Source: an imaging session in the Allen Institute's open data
# Inhibitory cells in visual cortex tell apart stripes of the same orientation

Turn a pattern of stationary stripes through half a circle and its orientation is unchanged. Only the placement of the light and dark bars can differ. A neuron that cares about orientation alone should not notice, and neither should one that averages over many differently tuned neighbours, as cortical inhibitory cells are often thought to do.

In this mouse, about half of the inhibitory cells recorded in a patch of primary visual cortex noticed. One of the two same-orientation pairs drove more distinct activity than any two gratings at right angles. The difference lasted as long as the stripes stayed on the screen. It was strongest from 200 µm down, where it changed gradually across the tissue. Nearer the surface, a group of cells was pushed down after each new grating and took seconds to climb back. Meanwhile nearly all the cells rose and fell together as the mouse moved.

## The circuit and the experiment

Cortical inhibition comes from several families of cells. Parvalbumin (PV) cells give fast inhibition near the cell bodies of excitatory neurons. Somatostatin (SST) cells inhibit dendrites. VIP cells mainly inhibit other inhibitory cells, especially SST cells, and layer 1 has inhibitory types of its own. Here all inhibitory families were targeted with the calcium indicator jGCaMP8s, so any assignment of a cell to a family is a guess.

The recording follows 501 cells in a 108-day-old male, in eight planes from 40 to 320 µm deep, each 400 µm wide and imaged about 11 times a second. The planes run from layer 1 to roughly the top of layer 4. Below, "upper" means the 268 cells at 40–160 µm and "deep" the 233 at 200–320 µm. Activity is fluorescence above a cell's baseline (% ΔF/F), and differences in it are given in percentage points. Values after ± are standard errors across trials.

The session is the opening, 15-minute stage of training in a change-detection task. A stationary grating stayed on the screen and turned by a right angle every 6 to 11 seconds, 120 times in all, among the angles 0°, 90°, 180° and 270°. A drop of water followed each change by about 0.11 s, whatever the mouse did. In the published protocol the grating fills the screen with sharp-edged bars 12.5° wide (Garrett et al., 2020, eLife). The images themselves were not available, so the idea that a half turn shifts or swaps the bars is an inference from the design.

## 1. Half the cells tell apart gratings of the same orientation

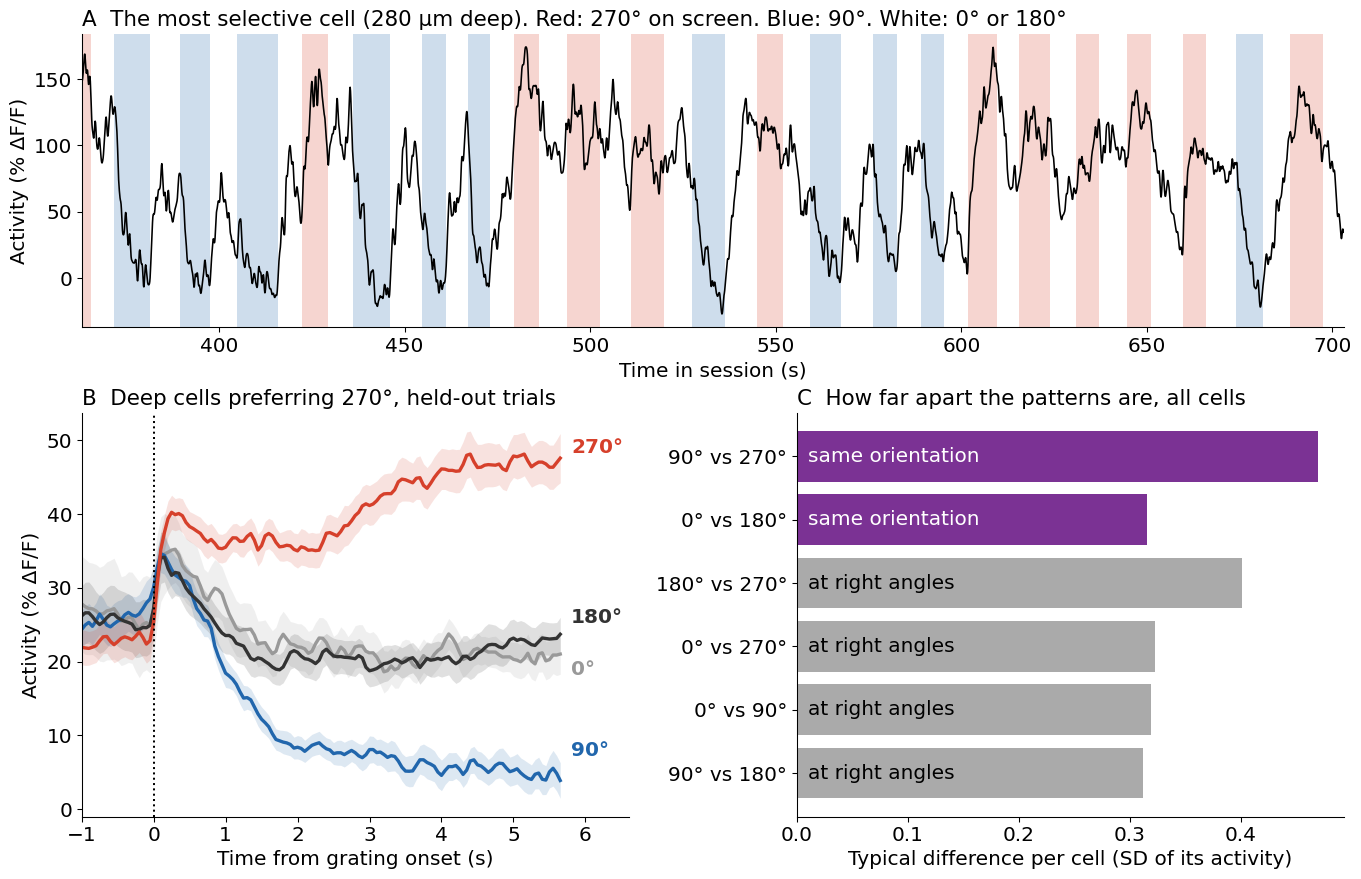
Between 2 and 5.5 s after a change, well after the opening burst, 195 cells (39%) were reliably more active for one of the 90° and 270° gratings than for the other. Shuffled trials typically gave no such cells and matched this count once in a thousand. The 0° and 180° gratings were distinguished by 135 cells (27%), and at least one of the two pairs by 259 (52%). Only 90 cells (18%) preferred one orientation when the two versions of each were pooled.

The cells at 200–280 µm that favoured 270° show how large the effect was. On trials not used to pick them, they held at 43% ΔF/F for 270° and sank to 6% for 90°. Both perpendicular gratings left them in between, at 21%. For the group, and about half its individual members, the best and worst stimuli had the same orientation.

Across the whole population, 90° and 270° differed by 0.47 standard deviations of a typical cell's activity. Perpendicular pairs differed by 0.31 to 0.40, and 0° and 180° by 0.31. Orientation accounted for only 18% of the variation among the four sustained patterns (95% interval 12–30%). Five seconds after a change, the population identified the grating on 98% of held-out trials. Knowing only that the two orientations alternate would give about 50%.

The mouse moved and licked about equally for all four gratings, and allowing for movement, licking and time raised the count of 195 cells to 245. Light from the surrounding mesh of fibres, the neuropil, does not explain it either: 138 cells passed with no neuropil subtracted and 174 with all of it subtracted. The share distinguishing either pair was then 34% and 45%.

The likely cause is sensitivity to spatial phase, meaning the position of light and dark within a cell's receptive field, though differences in gaze or overall brightness could contribute. A cell driven by darkness at one spot will be excited when a dark bar covers that spot and will lose its drive when a light bar replaces it. Roughly equal excursions above and below an intermediate level are what such a cell should produce. PV cells are known to be broadly tuned for orientation, yet to differ from one another in ways that match their excitatory partners (Znamenskiy et al., 2024, Neuron). This session suggests that whatever pooling blurs orientation in inhibitory cells leaves much of the information about bar position intact.

## 2. The preference is arranged by depth and by place

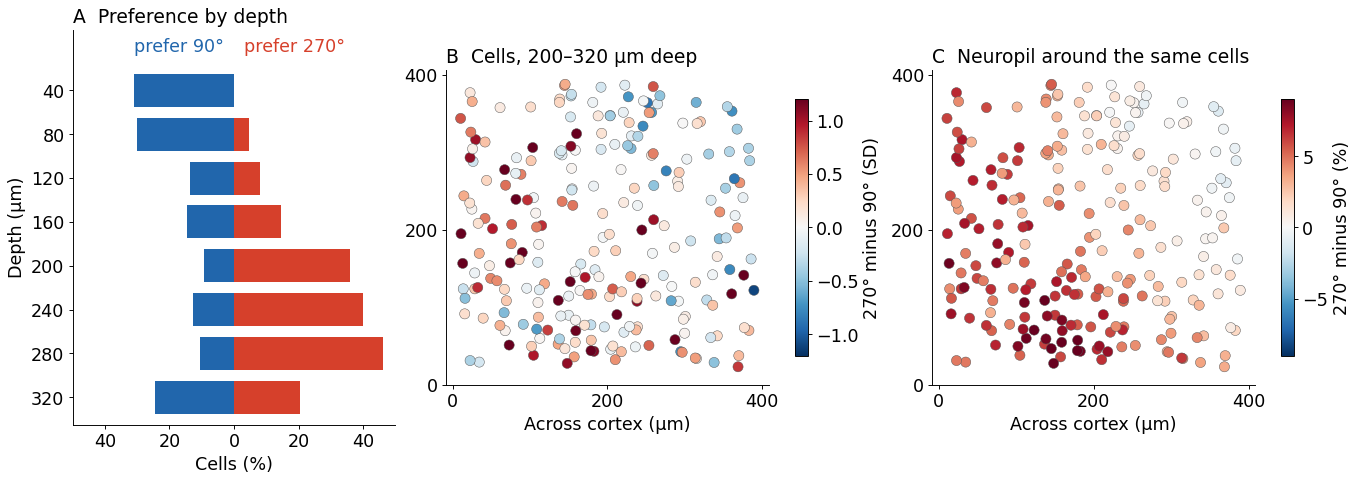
At 200–280 µm, 76 of 184 cells preferred 270° and 20 preferred 90°. At 40–80 µm the balance was reversed, with 3 of 118 cells preferring 270° and 36 preferring 90°. At 320 µm it was even, 10 against 12, though some light from 40 µm leaks into that plane. The deep bias is firm. The reversal near the surface is weaker evidence, because those cells fluctuate together: their average difference was marginal (p = 0.07) until movement and earlier activity were taken into account (p = 0.01).

The deep cells also changed their preference across the cortex. In the third of them at one side of the field, 38 preferred 270° and 7 preferred 90°. In the opposite third, about 240 µm away, the counts were 16 and 23. For single cells the gradient was noisy (correlation with position 0.33, p < 0.001), and neighbours often disagreed. In the neuropil it was smooth (0.86) and pointed the same way in all four deep planes. The cells kept their gradient when the neuropil was fully subtracted (0.30). Upper cells had no significant gradient, and deep cells had none for 0° against 180°.

Because the cortex holds a map of visual space, the simplest reading is that this gradient is a blurred image of a bar's edge, drawn in inhibition. Mouse visual cortex also contains patches dominated by responses to light or to dark (Tring et al., 2022, Nature Communications), which could give the same result. Receptive fields were not mapped, so the two accounts remain open. The opposite bias near the surface could arise if deep cells inhibit those above them, as SST cells do through their ascending axons. That is a guess.

## 3. Every kind of change sets off a fast burst, slightly later in layer 1

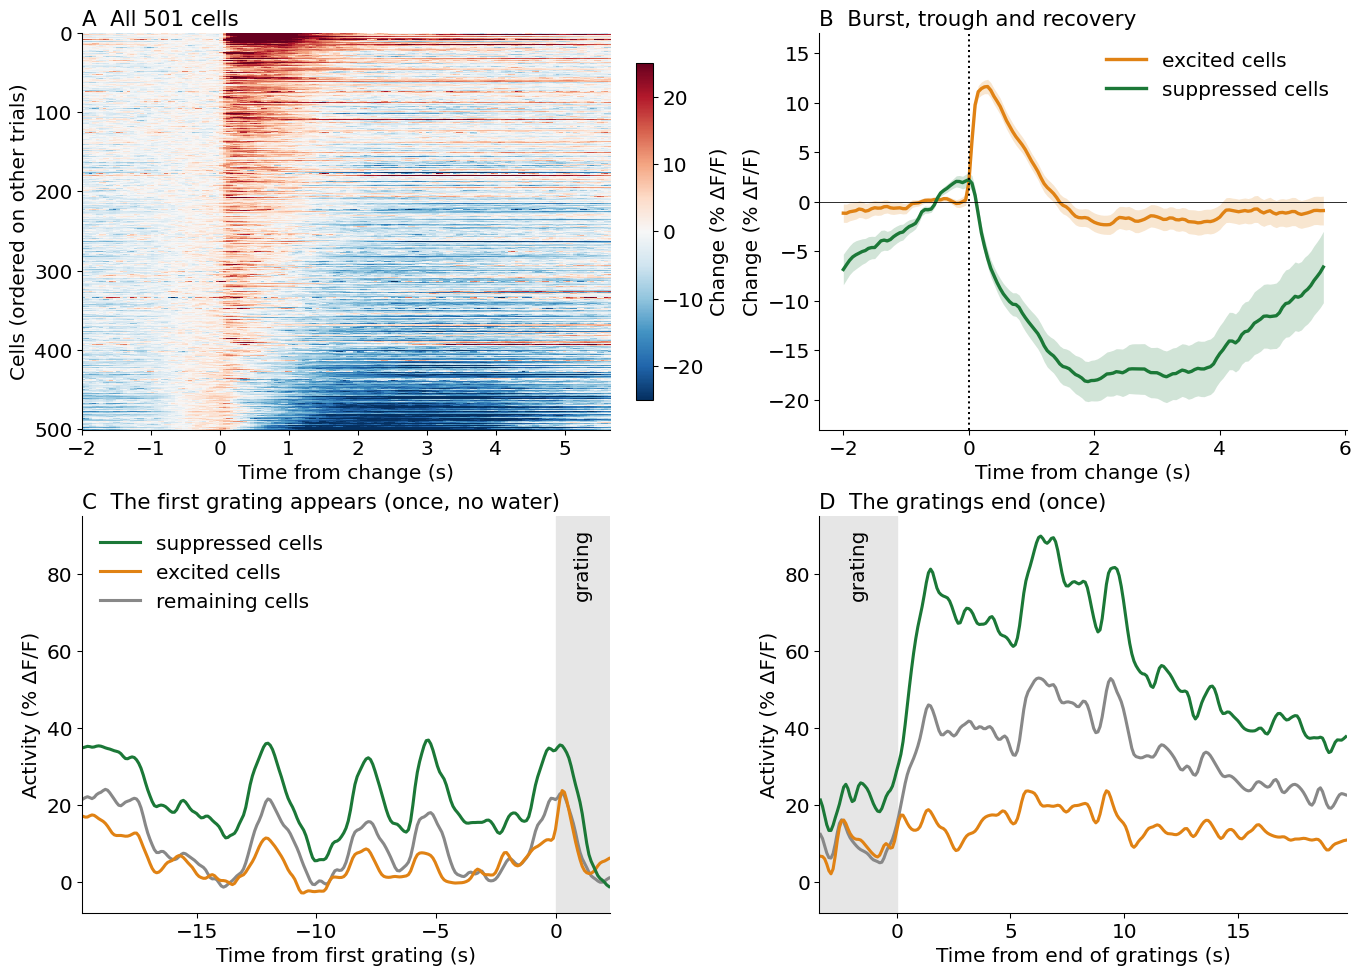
In the first half second after a change, 293 cells (58%) became more active, including 69% of deep cells and 50% of upper cells. The neuropil burst too, but 227 cells remained excited with all of it subtracted. Averaged over all cells, the burst was twice as large in the deep planes, 7.9 points against 3.9. The median excited cell reached half its peak about 65 ms after the logged change, and 88% did so before the water was triggered. The burst therefore begins as a visual response.

It was much less choosy than the activity that followed. The cells that favoured 270° jumped by 11 points for that grating in the first 0.2 s, but also by 6.5 points for 90°, the grating that would go on to shut them down.

From 80 to 320 µm the median half-rise was 60 ms, with no trend with depth. Cells in layer 1, at 40 µm, took 90 ms, though those at 120 µm were not reliably faster. Resampling the trials put layer 1's overall lag between 10 and 33 ms. Timing this fine comes from pooling changes that fell at different moments between images, and it holds only for groups. The order of individual cells repeated poorly between sets of trials (correlation 0.23).

A right-angle turn brightens some parts of the screen and darkens others, so it should briefly excite both light-driven and dark-driven inputs. Inhibitory cells that collect both would burst at any change and only afterwards settle to a level set by the new pattern. Layer 1 may lag because its input is more indirect, or because its cells accumulate calcium more slowly.

## 4. A mostly superficial group is pushed down after each change and recovers slowly

The burst gave way to a longer trough. From 1.5 to 3.5 s after a change, 260 cells (52%) were less active than before it. Upper cells fell by 6.9 ± 1.3 points from a level of 26%, about twice the fall in deep cells. The size of the fall depended on the new grating, from 12 points for 270° to almost nothing for 180°.

Sixty-two cells (12%) were already falling in the first half second. They were commonest at 80–120 µm, where they made up about a quarter of the population. They dropped from 45% to 28% ΔF/F, stayed low until about 4 s, and were still climbing when the next change arrived. Their early fall depends on neuropil correction, since the surrounding burst hides it in all but four of them. Their later trough was present in the uncorrected light of 59.

A pause in movement does not explain the trough. The wheel moved about as much during it as before it (2.8 against 2.6 cm/s), and allowing for movement and licking deepened the fall in upper cells to 9.5 points. Nor does the act of licking. Once drinking had begun, the fall was 8.7 ± 3.1 points on the 22 changes with no lick within 2 s, and 8.0 ± 1.6 on the others. The water itself remains a possible contributor.

When the gratings stopped, with the wheel almost still, the suppressed cells leapt from 23% to 73% ΔF/F, twice their session average, and stayed near there for about ten seconds. The excited cells merely returned to their average of 17%, while the remaining cells rose from 8% to 44%. Yet the absence of a grating was not enough to lift the suppressed cells. In the 20 s before the first one appeared they averaged 22%, close to their 18% when the mouse sat still in front of a grating. The closing surge happened only once, and could be a rebound from inhibition or a jolt of arousal.

The suppressed cells behave as though a new grating pushes them down for a few seconds. VIP cells are the natural candidates. They are suppressed by high-contrast gratings and are tuned to contrast in the opposite way to SST cells (Millman et al., 2020, eLife). In trained mice they ramp up between familiar images and drop when each image arrives (Garrett et al., 2020). A slower sawtooth of the same shape is present here at the very start of training. It may reflect recovery from inhibition and need not imply that the cells expect anything.

## 5. The sustained pattern does not adapt away

An unchanging image might be expected to fade from the cortex. Here the gap between 270° and 90°, in the cells that favoured 270°, grew from 24 points at 1–2 s to 42 points at about 5 s. Slow calcium accumulation could account for much of that growth, so the safe conclusion is that the signal persists. It also lasted through the session. The cells' preferences in the two halves correlated at 0.90, and patterns from the first 40 changes identified all of the last 40 gratings. Small eye movements may help by continually refreshing the edges, though eye position was not available.

The burst was about a fifth smaller over the last 30 changes than the first 30, but the decline was not reliable, and none remained once movement and prior activity were allowed for. The burst did not depend on how long the previous grating had lasted, or on whether the new grating was a return to the one before.

The previous grating did leave a trace. The pattern separating 270° from 90° fell by half within 0.8 s of being replaced and faded without reversing, so there was no sign of a negative afterimage. At 3–5.5 s the cells still revealed which of the two possible gratings had come before on 80% of trials, where shuffles reached at most 63%. Correcting for the decay of calcium lowered this to between 66% and 78%, depending on the correction. Much of this apparent memory may be lingering calcium, and it is weak evidence for lingering spikes.

## 6. Nearly all the cells rise together when the mouse moves

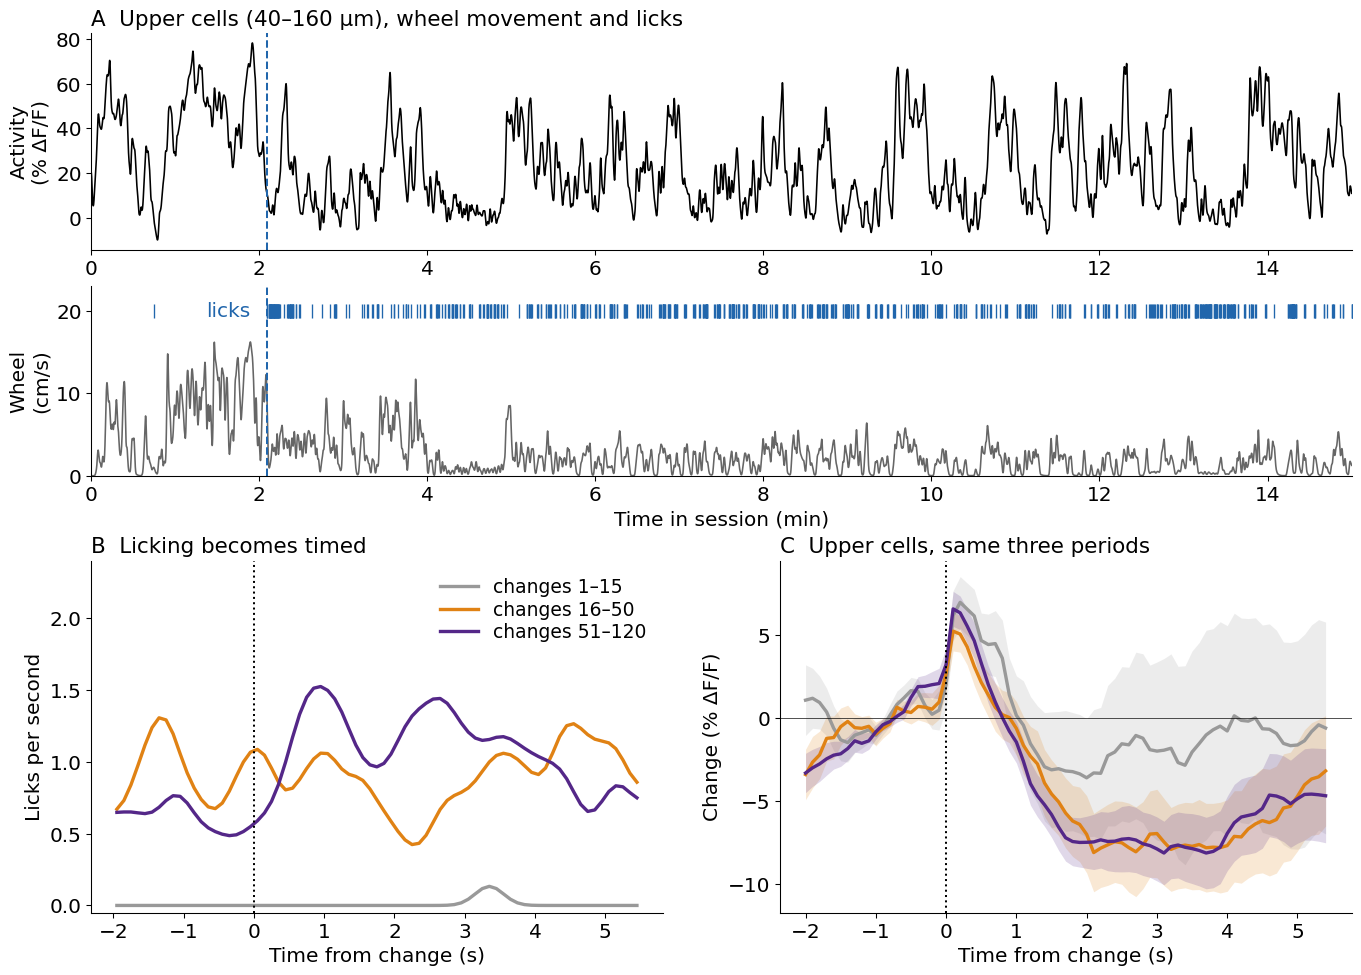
The largest signal in the population was a common rise and fall lasting seconds. It carried 43% of the variance in smoothed activity, moved 95% of cells in the same direction, and followed the wheel (correlation 0.54, against at most 0.23 when the records were shifted in time). Running is known to raise the activity of PV, SST and VIP cells alike during visual stimulation (Pakan et al., 2016, eLife).

The balance between body and screen shifted with depth. In upper cells, movement uniquely predicted about 14% of the variance in held-out activity, and the identity of the grating about 5%. In deep cells each predicted about 11%. Licking added 1% or less.

Fast running was not required. Late in the session the mouse did little more than rock the wheel, yet the upper cells surged almost as high as they had during its early runs. They probably follow arousal, conveyed by neuromodulators and long-range input, for which the wheel is an imperfect gauge.

## 7. The trough was in place before licking became timed

For the first 126 s the mouse ran at an average of 6.4 cm/s and licked once. Then it began licking steadily and slowed down. It may have found the water, or the spout may have been moved, since this session also serves to position it (Garrett et al., 2020). Between the half minutes before and after that moment, upper cells dropped from 44% to 18% ΔF/F, probably because running subsided.

At first the licks ignored the changes. Over changes 16–50 the mouse licked 0.97 times a second just before a change and 0.96 times just after. Over changes 51–120 the rates were 0.59 and 1.34, so licking was now clearly timed (p < 0.001), although the boundary was chosen by eye. The mouse may have been responding to the drop or the sound of the valve, so this does not show that it had learned about the grating.

The trough did not follow this shift. In upper cells it was 7.2 ± 2.3 points while licking was untimed and 7.6 ± 1.7 once it was timed. The burst was there from the start: across cells, the early response in the first 15 changes, before steady licking, closely resembled the response afterwards (correlation 0.83).

The trough, however, was only 2.5 ± 4.5 points in those first 15 changes. That alone is no reliable difference (p = 0.3), but the cells were then starting from a high level, which usually brought a larger fall. Allowing for starting level and movement, the trough was about 11 points shallower than afterwards, a larger shortfall than in any later 15 changes. Drinking may therefore deepen it, though the end of running or growing familiarity with the gratings could do the same.

Reward activates most VIP cells across the cortex in mice learning an auditory task (Szadai et al., 2022, eLife). No comparable added wave stood out here once the mouse began to drink, and the most VIP-like cells went down after each drop. Every drop came with a new full-screen grating, however, so visual suppression could have hidden a response to reward.

## What this session adds

In one patch of cortex in one mouse, inhibition at the outset of training was already detailed and organised by depth. Deep cells announced each change within a tenth of a second and then held a pattern that probably reflects where the bars lay. Upper cells followed the animal's movement more than the grating's identity, and some were pushed down for seconds after each change. To the task, 90° and 270° are the same thing. To the deep cells they were the most different stimuli in the set, and it remains to be seen whether training erodes that distinction.

